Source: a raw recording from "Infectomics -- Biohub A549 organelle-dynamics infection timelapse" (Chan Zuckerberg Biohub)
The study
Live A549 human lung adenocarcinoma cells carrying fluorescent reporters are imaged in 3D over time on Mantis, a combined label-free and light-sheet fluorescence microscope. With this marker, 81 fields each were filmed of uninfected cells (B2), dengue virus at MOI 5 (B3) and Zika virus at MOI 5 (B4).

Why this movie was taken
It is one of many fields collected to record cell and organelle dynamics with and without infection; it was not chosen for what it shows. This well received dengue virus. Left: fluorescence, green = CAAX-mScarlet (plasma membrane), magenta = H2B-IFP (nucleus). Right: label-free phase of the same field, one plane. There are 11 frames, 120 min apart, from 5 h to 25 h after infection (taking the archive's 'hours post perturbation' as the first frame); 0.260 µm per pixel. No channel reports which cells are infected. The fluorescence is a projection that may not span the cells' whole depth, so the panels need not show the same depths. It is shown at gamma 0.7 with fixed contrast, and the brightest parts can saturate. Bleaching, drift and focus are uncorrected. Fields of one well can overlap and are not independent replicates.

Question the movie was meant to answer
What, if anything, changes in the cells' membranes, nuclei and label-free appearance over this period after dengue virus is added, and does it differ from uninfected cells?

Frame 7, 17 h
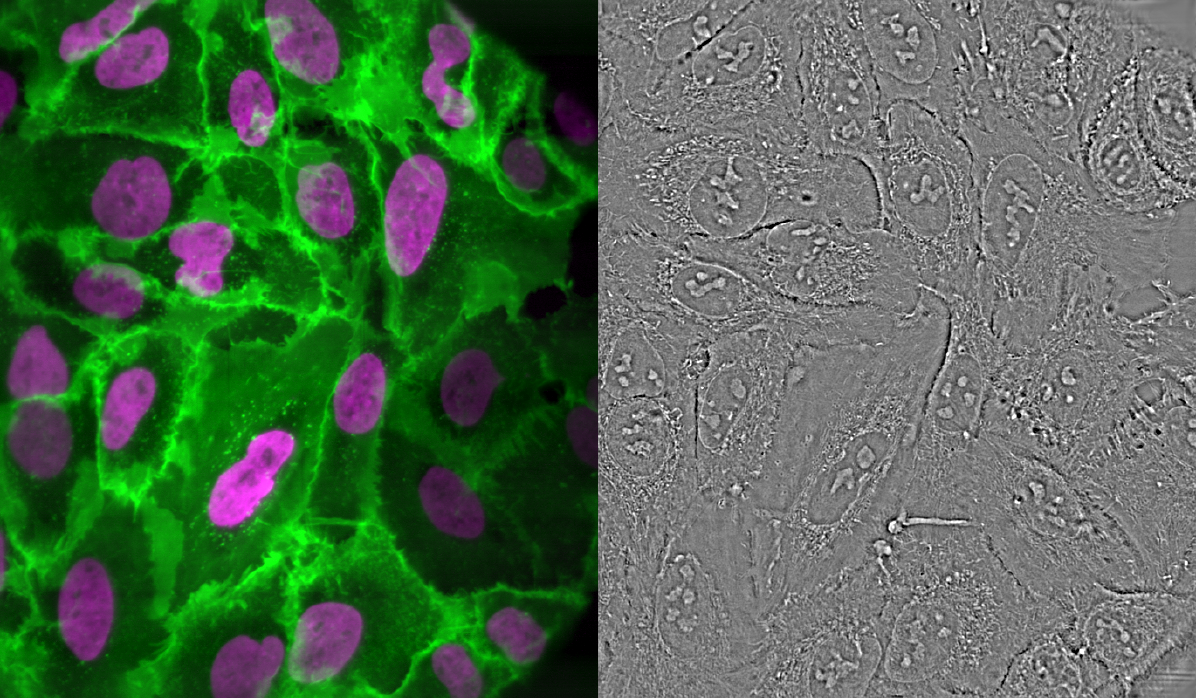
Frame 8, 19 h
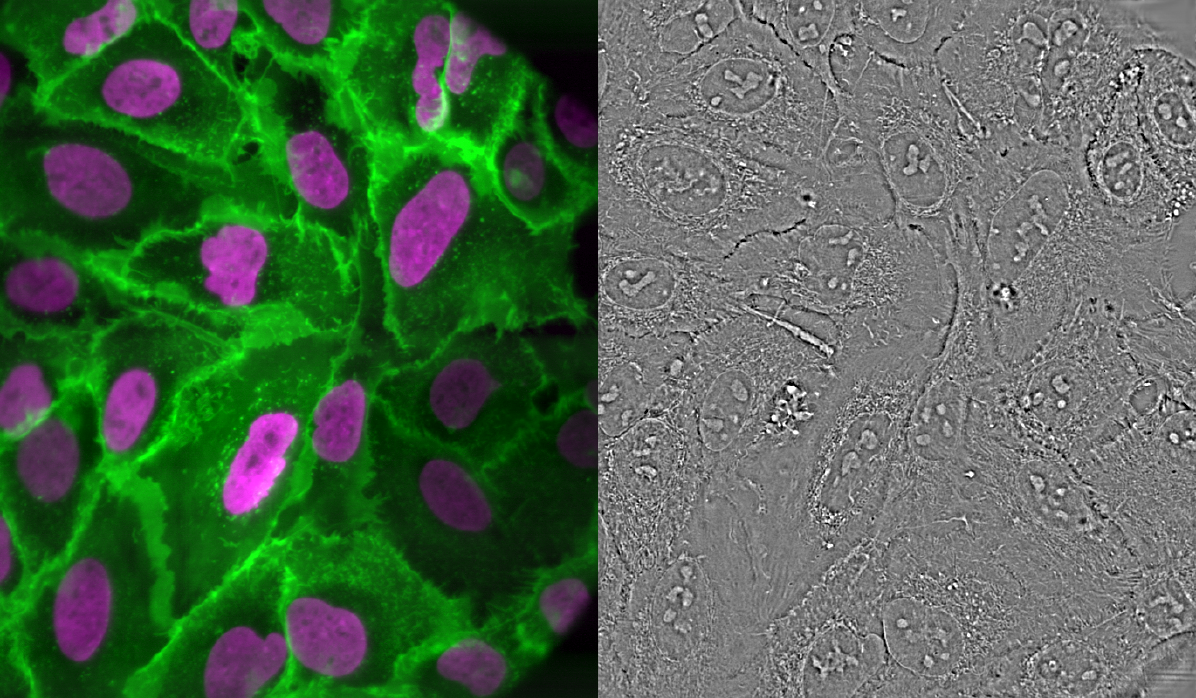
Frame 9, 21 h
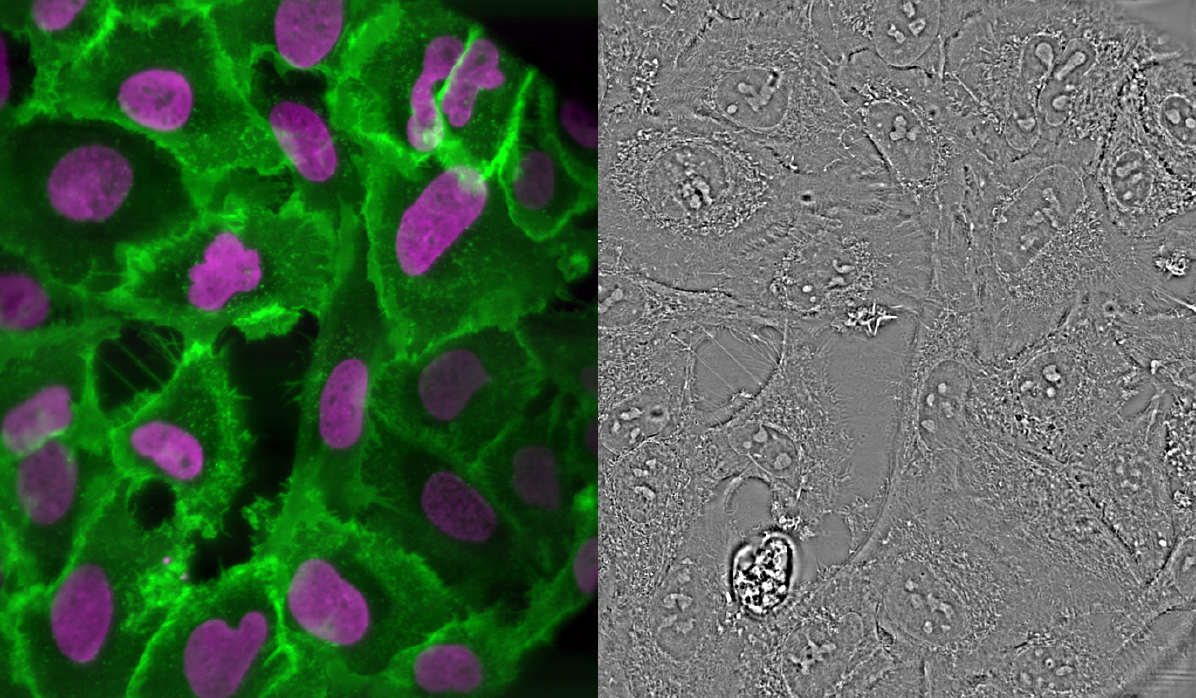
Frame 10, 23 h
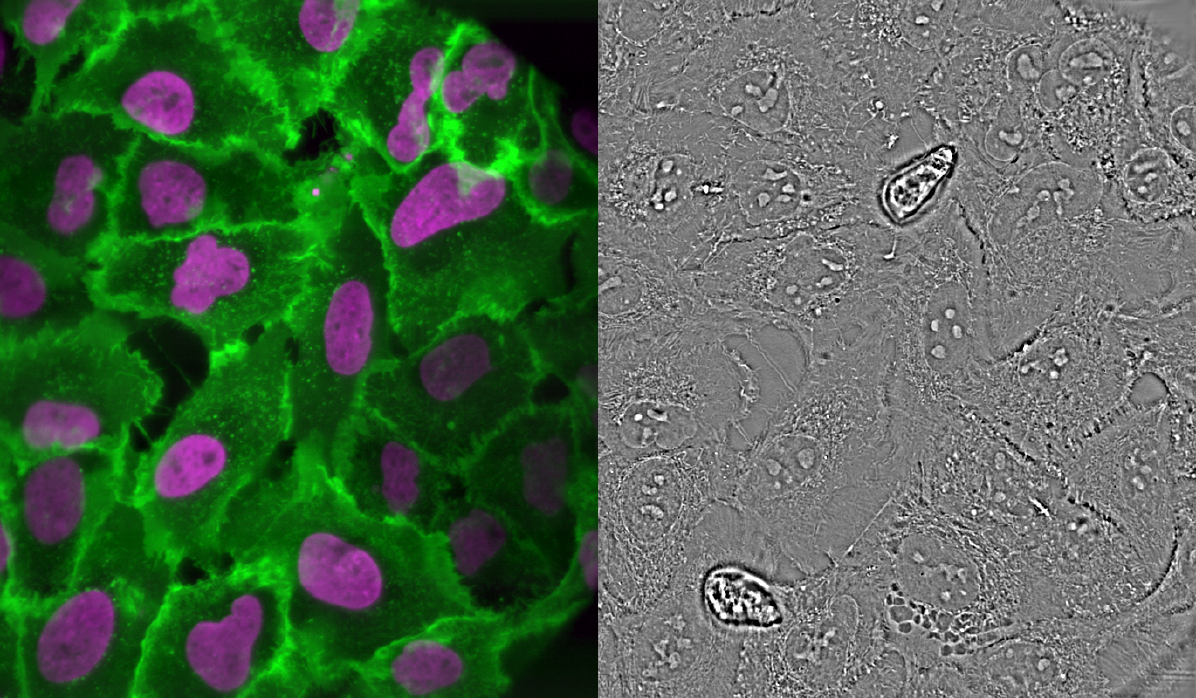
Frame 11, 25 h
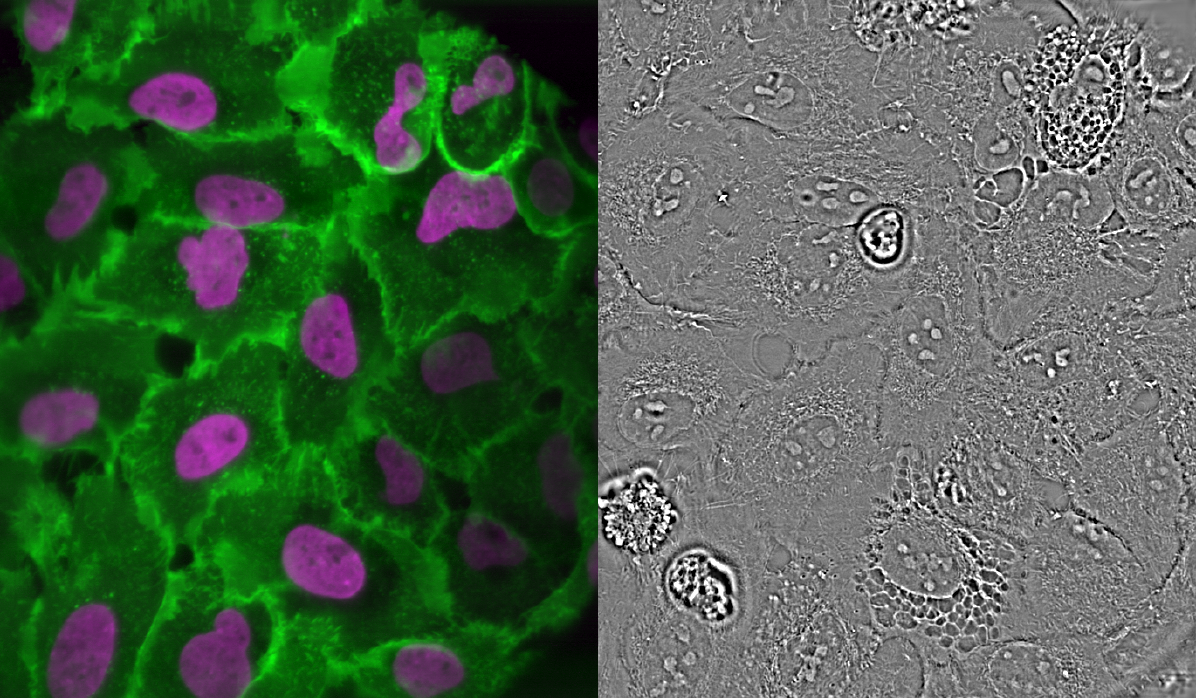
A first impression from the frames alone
Perinuclear foam surrounds a nucleus that still looks healthy, within about 2 to 4 h. Seen: at 21 h this cytoplasm is only finely granular. At 23 h rounded compartments cluster beside one nucleus, and by 25 h they largely surround it. The H2B nucleus stays smooth with nucleoli, and CAAX-mScarlet outlines few or none of the compartments. Known: flavivirus replication remodels perinuclear ER, and Zika virus can cause ER-derived vacuolation (cited in the notes). Inference: the membranes may be swollen ER or enlarged endosomes that carry little CAAX, in a non-apoptotic, paraptosis-like process. According to the notes, the foam recurs in the other dengue-treated fields examined and not in three uninfected ones.

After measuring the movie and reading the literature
Bubble-like vacuoles fill dengue-exposed cells within hours
About a day after dengue virus was added, three lung cells in two filmed fields were packed with watery-looking bubbles, in the best-followed cell within about two to four hours around a still normal-looking nucleus, and no such cell was seen in three uninfected fields from a single control well.

What is untested comes first: no channel marks infection, ER or endosomes, there is one well per condition, and the film ends at 25 h. Cause, compartment and fate are therefore inferred.

What is seen: three clear foam cells, two in this movie and one in the other dengue field opened. Foam is in 2 of 2 dengue fields, 0 of 3 uninfected fields and 0 of 1 Zika field. Total cells were not counted and scoring was not blind.

In the named cell the cytoplasm is finely granular at 21 h, has a cluster of walled compartments on one side of the nucleus at 23 h, and is foamy most of the way round at 25 h. Compartments are about 2.3-2.5 µm across, with interiors (grey 86, then 79) darker than nucleoplasm (about 120). If bright means dense, as nucleoli suggest, these are watery vacuoles and not lipid droplets. Texture rises from SD 28.7 to 54.0, although the segmented count goes from 60 to 57, so spreading is by eye. The nucleus stays smooth: 335, 329, 311 µm², solidity 0.98.

CAAX gains no correlation with phase when foam appears. But the upper-right foam cell, which changed between 23 and 25 h, has a CAAX mesh over one end, so low CAAX holds for one of two cells.

The phase panel is a single plane, so projection did not create the foam; vacuoles outside that plane could have been missed earlier, making 2-4 h an in-plane bound. The fluorescence projection could hide CAAX on thin membranes. My detector also flags rounded and blebbing cells and largely misses the named cell, so the comparison rests on visual review. A few uninfected cells hold one to three isolated compartments.

The best reading is virus-associated swelling of an internal compartment, most likely ER (about 60%). Endosomes or macropinosomes are the main rival (about 28%), and a cause other than virus is possible (about 25%). Paraptosis is not shown: no foam cell was followed to death, and no dying cell was traced back to foam.

The record has no paper. The nearest paper opened shows DENV-2 enlarging ER visibly by DIC at 12 h in fixed cells; Zika vacuolation is well described, and its closest time-lapse paper could not be opened. What remains new is a live A549 sequence bounded to 21-25 h: a new case of a known kind. ER and LAMP1 reporters, viral-antigen staining of the same cells, inactivated virus and replicate wells would decide it.

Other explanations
Compartment:
1. Endosomes, lysosomes or macropinosomes (methuosis- or PIKfyve-like): about 28%. For: rounded, packed, watery; A549 can undergo drug-induced methuosis (PMC9267113, abstract only); CAAX mesh in the upper-right cell. Against: no CAAX gain in the named cell, but the projection may hide thin membranes.
2. Mitochondria, alone or with ER: about 6%; no marker.
3. Lipid droplets: about 3%. Against: interiors darker than nucleoplasm, whereas droplets should be bright; polarity is inferred from bright nucleoli.
4. Surface blebs or apoptosis: about 3% for the named cell (stable nucleus); more likely for the Zika grape-like cells, and possibly part of the upper-right mesh.
Cause:
5. Well, medium, phototoxic or chance effect and not virus: about 25%. Against: same imaging schedule in uninfected fields without foam. For: one well per condition, few cells.
6. Focus, display or compression artefact: under 2% for the foam itself; a plane shift could shorten the apparent onset.

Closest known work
Nearest opened: PMC3366941 (passages). DENV-2 grossly enlarges ER visible by DIC, with GRP78/GRP94 and viral E/NS3, in fixed 2fTGH cells at 12 h; absent in mock; MOI 5 stated for the lovastatin experiment. Same: dengue, label-free-visible change. Differs: fixed, other cells, earlier; passages read describe no foam of separate vacuoles and no live onset. Left as new: a live A549 sequence with foam appearing between 21 and 25 h and a stable nucleus.
PMC5470047 (Monel 2017, attempted, not in the open collection; known through citing papers): Zika, massive ER-derived vacuolation with time-lapse and paraptosis-like death in HeLa, fibroblasts, astrocytes. Probably closest in appearance; I could not check whether dengue was tested.
PMC7508361 (passages): Zika, caspase-independent paraptosis-like vacuolation in myoblasts, 48 h.
PMC9555206 (passages): Zika vacuoles in neural progenitors, reduced by heparin.
PMC6971992 (passages): review, Zika and ER vacuoles.
PMC11546839 (passages): paraptosis review; limited data on viruses.
PMC8121593 (passages): dengue added to blood, vacuolated mononuclear cells 82.5% against 24.1% mock at 24 h, tied to TNF-alpha; other cell type.
PMC6249643 (abstract only): label-free cytopathic effects of other viruses.

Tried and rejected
Results that went against the reading or failed:
- Full-field blob detector does not measure foam frequency. It finds the upper-right cell (81 spots) and the B3_005001 edge cell (11), largely misses the named cell, and flags rounded or blebbing cells: main at 5, 11, 13 and 21 h, B3_005001 from 13 h, Zika up to 45 spots. Uninfected: one 9-spot cluster, at 7 h in B2_002002, which by eye is a contracted granular cell edge.
- Compartment count fell from 60 to 57 between 23 and 25 h.
- CAAX correlation exceeds its shift null before and after foam; the visible mesh gives only 0.21, a weak positive control.
- First nucleus track jumped to a neighbour before 21 h and its vacuole sizes included merged regions above 100 µm; both redone in a check.
- No rounded holed cell could be traced to a foam cell at 2-h sampling.
- Uninfected B2_008005 has one to three isolated round compartments in a few cells, some possibly micronuclei.
- Visual scoring was not blind.

